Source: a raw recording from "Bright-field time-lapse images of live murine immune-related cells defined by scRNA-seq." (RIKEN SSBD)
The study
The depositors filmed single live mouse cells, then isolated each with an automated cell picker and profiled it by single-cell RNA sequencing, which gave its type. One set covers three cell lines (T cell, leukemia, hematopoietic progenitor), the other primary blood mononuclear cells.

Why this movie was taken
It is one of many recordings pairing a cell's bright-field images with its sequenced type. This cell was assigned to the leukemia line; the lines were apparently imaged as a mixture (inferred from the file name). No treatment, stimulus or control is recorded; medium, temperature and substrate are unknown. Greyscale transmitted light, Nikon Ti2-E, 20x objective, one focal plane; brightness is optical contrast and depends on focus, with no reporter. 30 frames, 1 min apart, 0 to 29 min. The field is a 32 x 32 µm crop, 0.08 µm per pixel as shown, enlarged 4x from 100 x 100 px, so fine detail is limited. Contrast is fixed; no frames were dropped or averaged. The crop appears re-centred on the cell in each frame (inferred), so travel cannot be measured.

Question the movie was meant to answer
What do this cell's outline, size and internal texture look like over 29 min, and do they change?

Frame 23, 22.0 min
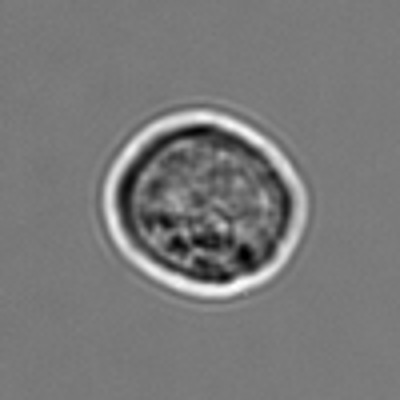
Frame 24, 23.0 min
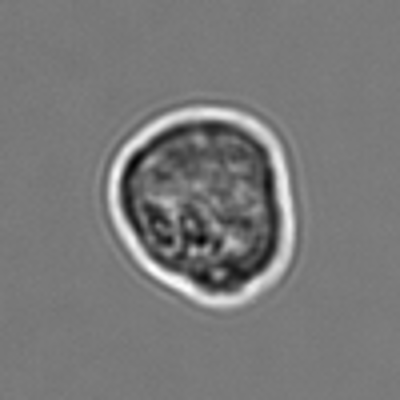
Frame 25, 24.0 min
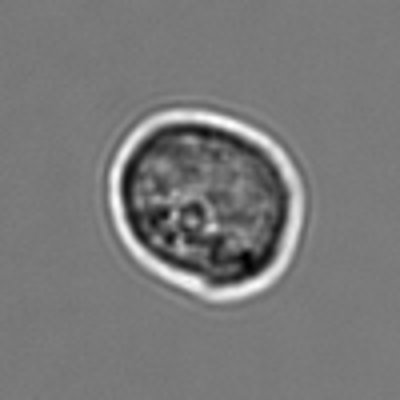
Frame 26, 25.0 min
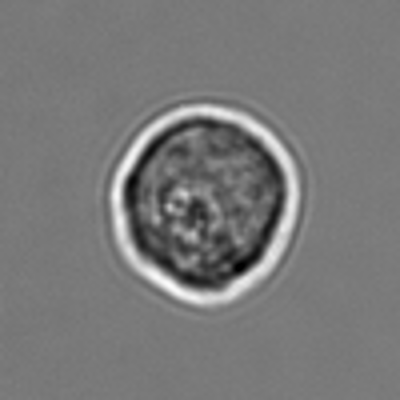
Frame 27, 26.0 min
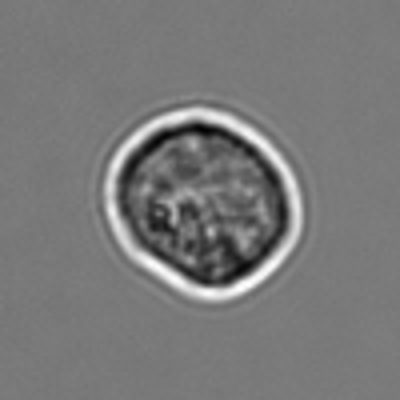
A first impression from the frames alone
Width and length alternate on successive frames, suggesting a cortical oscillation faster than the camera. Seen: the cell is wide at 22 min, narrow and long at 23, wide at 24, narrow and long at 25 and wide at 26, with only small area changes. A shorter alternation occurs earlier: long at 7, wide at 8, narrow at 9, wide at 10 min. The notes treat each step as a separate contraction. Flipping on every frame is what an oscillation with a period near 2 min, or a faster aliased one, would look like. Known: rounded or detached cells can show whole-cell actomyosin oscillations on scales of tens of seconds to minutes. Inference: this cell may have bouts of global cortical oscillation rather than unrelated local tightenings. Five frames can alternate by chance, and tilt can mimic the exchange.

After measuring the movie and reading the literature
Cell's width-length flip: no rhythm shown
One rounded leukemia cell changes outline from minute to minute, but its run of wide and long frames is no more regular than the same frames in random order, so no rhythm is shown, although a very short or fast one could have been missed.

Does this rounded leukemia cell beat, flipping between wide and long each minute, or does it change shape irregularly? The tests that would settle it, fast imaging and a myosin inhibitor, cannot be run on this movie, and a five-frame bout of the size seen would be detected here only 14-21% of the time. The conclusion is therefore that a rhythm is not shown, not that it is impossible.

The shape changes are real. From 22 to 26 min the width-to-height ratio reverses direction at 4 of 4 steps, on four ways of drawing the outline, including unenlarged pixels, while area stays within about 1%. Halo strength is steady and no frames repeat. But two of the three 'wide' frames, at 24 and 26 min, exceed their height by no more than one original pixel. The fitted aspect ratio does not alternate; a weak, usually diagonal long axis changes direction, and a local bulge appears at 23 min. The cell is wider still at 27 min, breaking the run, and at 7-10 min it is always taller than wide.

A period near two frames should make neighbouring frames anticorrelated. Lag-1 autocorrelation is +0.16, and an equally strong five-frame zigzag occurs in 24% of shuffles. None of seven shape series, four outlines or 18 axis directions beats shuffled frames. A movie-long 2 min alternation would be found in 97% of trials, but a 1.3 min period in none. Some results lean towards alternation without significance: the last ten frames give -0.29 (p 0.27) and aspect ratio's best window has p 0.18.

Rigid rotation is not the main cause: texture and outline turns correlate at 0.08, and undoing rotation removes about a tenth of the squared change. Texture persists, arguing against a large tumble; small tilts in one focal plane remain possible. Re-centring cannot make width and height alternate, but slow sampling and choosing a short excerpt can make irregular change look rhythmic.

None of five other cells shows the alternation, though all protrude or crawl and are weak controls.

The record reports no such behaviour, and no paper was found. The nearest work opened, PMC4275901, describes irregular minute-scale fluctuations of suspended fibroblasts, with contraction prevented by blebbistatin; PMC8982894 describes true periodic cortical waves in blastomeres. Ordinary irregular fluctuation in this one cell is the likeliest reading (about 80%). Its cause, including any role of actomyosin, is untested.

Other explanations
1. Bout of cortical oscillation near 2 min. For: 4 of 4 steps reverse on four outlines; last-10-frame lag-1 is -0.29; power for such a bout is low. Against: equal windows in 24% of shuffles; p 0.27; aspect ratio does not alternate; 27 min breaks it. About 7%.
2. Faster oscillation aliased by the camera. Zero power at a 1.3 min period; untestable here and without positive evidence. About 5%.
3. In-plane rotation of an out-of-round cell. For: texture turns -25, +21, +13, -17 degrees at some steps. Against: correlation with outline-axis rotation 0.08 (p 0.35, 22 usable steps of 29); undoing rotation lowers squared mode change only from 0.0627 to 0.0566; the control recovered 15 degrees in both. It may contribute at single steps (1 to 2, 2 to 3, partly 22 to 23 min). About 2% as sole cause.
4. Out-of-plane tilt. Texture persists at 0.46-0.59 across 22-26 min against a mirrored-frame 95th percentile of 0.27, so no large tumble; small tilts remain possible in one focal plane. About 6% as main cause.
5. Focus, segmentation or processing. Halo strength is 0.96-1.08 in the window and no frames are duplicated. Re-centring only translates the crop and no frames were averaged or dropped (record), so neither makes W/H alternate. The 4x enlargement does not create it: it survives at original pixels, though the excess width at 24 and 26 min is at or below one such pixel. One-minute sampling and choosing a five-frame excerpt can make irregular change look rhythmic; this is part of the best explanation.

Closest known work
PMC4275901 (opened), the nearest: suspended, rounded 3T3 fibroblasts show slow irregular fluctuations on the scale of minutes, 'possibly slow oscillations'; blebbistatin prevented contraction. Same: rounded cells, irregular minute-scale shape change. Differs: fibroblasts held in optical traps, force measurement and drugs. Left as new: only that one leukemia cell shows small irregular outline changes; no new kind of behaviour. It cites Salbreux et al. 2007, shape oscillations of non-adhering fibroblasts, seen here as a title only.
PMC8982894 (opened): periodic cortical contraction waves in isolated mouse blastomeres; says pulsed-contraction periods range from 60 to 200 s. Same: cell-autonomous shape change; the range covers 2 min. Differs: embryonic cells with demonstrated periodicity.
PMC2705188 (opened): only reference-list hits (Paluch 2005, Pletjushkina 2001) on cortical oscillations.
PMC4709586 (search abstract only): non-periodic deformation of reconstituted actomyosin droplets.
A 1989 report of periodic cortical oscillation in lymphoblasts lacking microtubules is remembered but not found: a lead only.

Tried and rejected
- Autocorrelation, turning points, alternating run and strongest window on seven shape series: none exceeded shuffles. Repeated on four outlines and 18 axis directions: none.
- Texture-registered frame: lag-1 +0.26, so no alternation was hidden by rotation; cumulative registration is approximate.
- Slow area cycle: a 10 min peak holds 36% of detrended power, p 0.20 against AR(1); rejected.
- The alternating-run test is a poor detector (8-21% power for 5-7 frame bouts), so its null result carries little weight.
- The first segmentation failed on the other movies; replaced and checked by overlay.
- Axis angles printed in a check are clockwise-positive and were not used as absolute angles.

